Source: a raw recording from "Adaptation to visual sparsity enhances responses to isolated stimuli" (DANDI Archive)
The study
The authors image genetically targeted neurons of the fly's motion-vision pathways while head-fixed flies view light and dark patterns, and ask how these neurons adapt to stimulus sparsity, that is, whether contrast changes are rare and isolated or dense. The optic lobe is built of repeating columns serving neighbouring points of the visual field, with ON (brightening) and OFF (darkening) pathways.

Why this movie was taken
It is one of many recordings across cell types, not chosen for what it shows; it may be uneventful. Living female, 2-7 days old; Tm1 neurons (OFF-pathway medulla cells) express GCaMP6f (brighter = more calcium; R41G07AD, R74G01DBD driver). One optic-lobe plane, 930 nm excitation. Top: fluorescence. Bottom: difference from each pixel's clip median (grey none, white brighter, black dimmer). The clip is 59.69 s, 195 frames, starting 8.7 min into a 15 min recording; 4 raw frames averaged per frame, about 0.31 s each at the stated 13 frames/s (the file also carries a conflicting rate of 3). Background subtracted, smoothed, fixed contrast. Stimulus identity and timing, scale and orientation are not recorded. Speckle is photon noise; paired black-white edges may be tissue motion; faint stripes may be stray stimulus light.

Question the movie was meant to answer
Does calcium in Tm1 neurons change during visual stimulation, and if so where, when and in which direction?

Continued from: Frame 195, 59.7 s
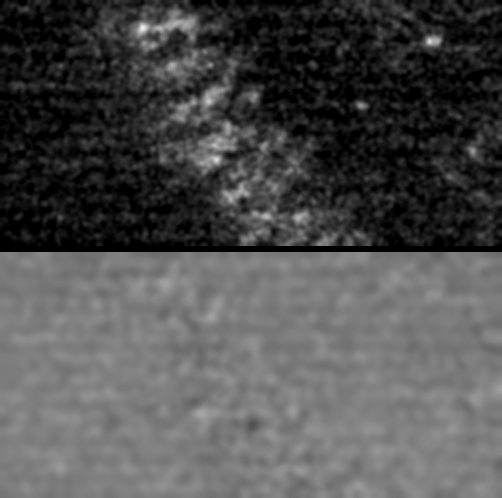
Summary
Tm1 neurons relay local darkening through the fly's OFF pathway. In other work, L2 excites Tm1 in each column, and Tm1 helps feed direction-selective T5 cells. Depolarization admits calcium, which GCaMP6f reports.

Here most columns stayed near resting calcium, interrupted by brief, local rises that were commoner in the second half. Lower columns flared singly at 1.5 and 2.8 s, and the edge column loaded strongly at 16.6 s. A group loaded in sequence from 33.5 to 34.5 s, and again at 38.2 s. The edge column flared at 40.0, 48.0, 54.8 and 56.0 s, and its inner neighbour at 52.6 and 58.2-58.5 s, with smaller rises in both at 42.8-43.1 s. Away from the lower end, part of a middle arbor nearly doubled at 29.8 s, two separate columns rose together at 35.7 s, and a middle column more than doubled at 55.1 s and rose again at 56.0 s. A thin fibre beside the band, probably a Tm1 axon, brightened three- to fivefold at 44.9, 54.8-55.1, 56.0 and 59.1 s. Strong loads mostly cleared within about 0.3-0.9 s, as expected when calcium entry stops and extrusion dominates, if the 13 frames/s rate is right. Weaker shared rises at 20.0 and 53.2 s are confounded by slight changes of plane. By 59.7 s the columns were back near rest.

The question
Partly answered. Tm1 calcium changes, and the convincing changes are increases confined to one or a few columns. They are clearest in lower columns at 16.6, 33.5-34.5, 38.2, 40.0, 48.0, 52.6, 54.8, 56.0 and 58.2 s, and in a middle column at 55.1 and 56.0 s. That middle arbor is the strongest case because it lies wholly inside the field and keeps its place. No decrease is convincing: no column fell beyond its usual fluctuation. This agrees with earlier work in which Tm1 terminals did not respond to bright bars (PMC8371135). The movie does not show that light caused any rise, because stimulus timing is unknown and spontaneous activity would look similar. It therefore says nothing firm about sparsity or adaptation.

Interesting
1. Uneven activity. Strong flares favour lower columns and later times, while visible upper arbors rise only modestly, as the topmost does at 12.9, 49.2 and 52.3 s. In another fly's Tm1 recording from this dataset most columns brightened together repeatedly, so sparse activity is not a fixed property of these cells. Stimulus position, excitability or indicator level could explain it; the pattern is fairly secure, its cause unknown. Mapping each column's receptive field and measuring responses to matched local darkening would separate these.

2. Columns rising in order or together. The edge column led its inner neighbour at 33.5-34.5, 37.8-38.2 and 42.8-43.1 s, but the neighbour flared alone at 52.6 and 58.2 s. The middle and edge columns flared within one frame at 54.8-55.1 s and together at 56.0 s, while those between changed little. Moving or patterned darkening, shared neuromodulation or chance could do this; confidence is low to moderate. Longer recordings in darkness and under repeated known stimuli, with shuffled-time correlations, would test it.

3. A flashing axon. The fibre brightened in place while parallel fibres did not, so calcium is likelier than movement. It shared the middle arbor's events at 54.8-56.0 s but not those at 44.9 and 59.1 s, so it may serve a terminal outside the plane. Confidence is moderate that it carries calcium and low about its owner. Fast volumetric imaging of sparsely labelled Tm1 cells, with a calcium-insensitive reference, would trace axon to terminal and control for movement.

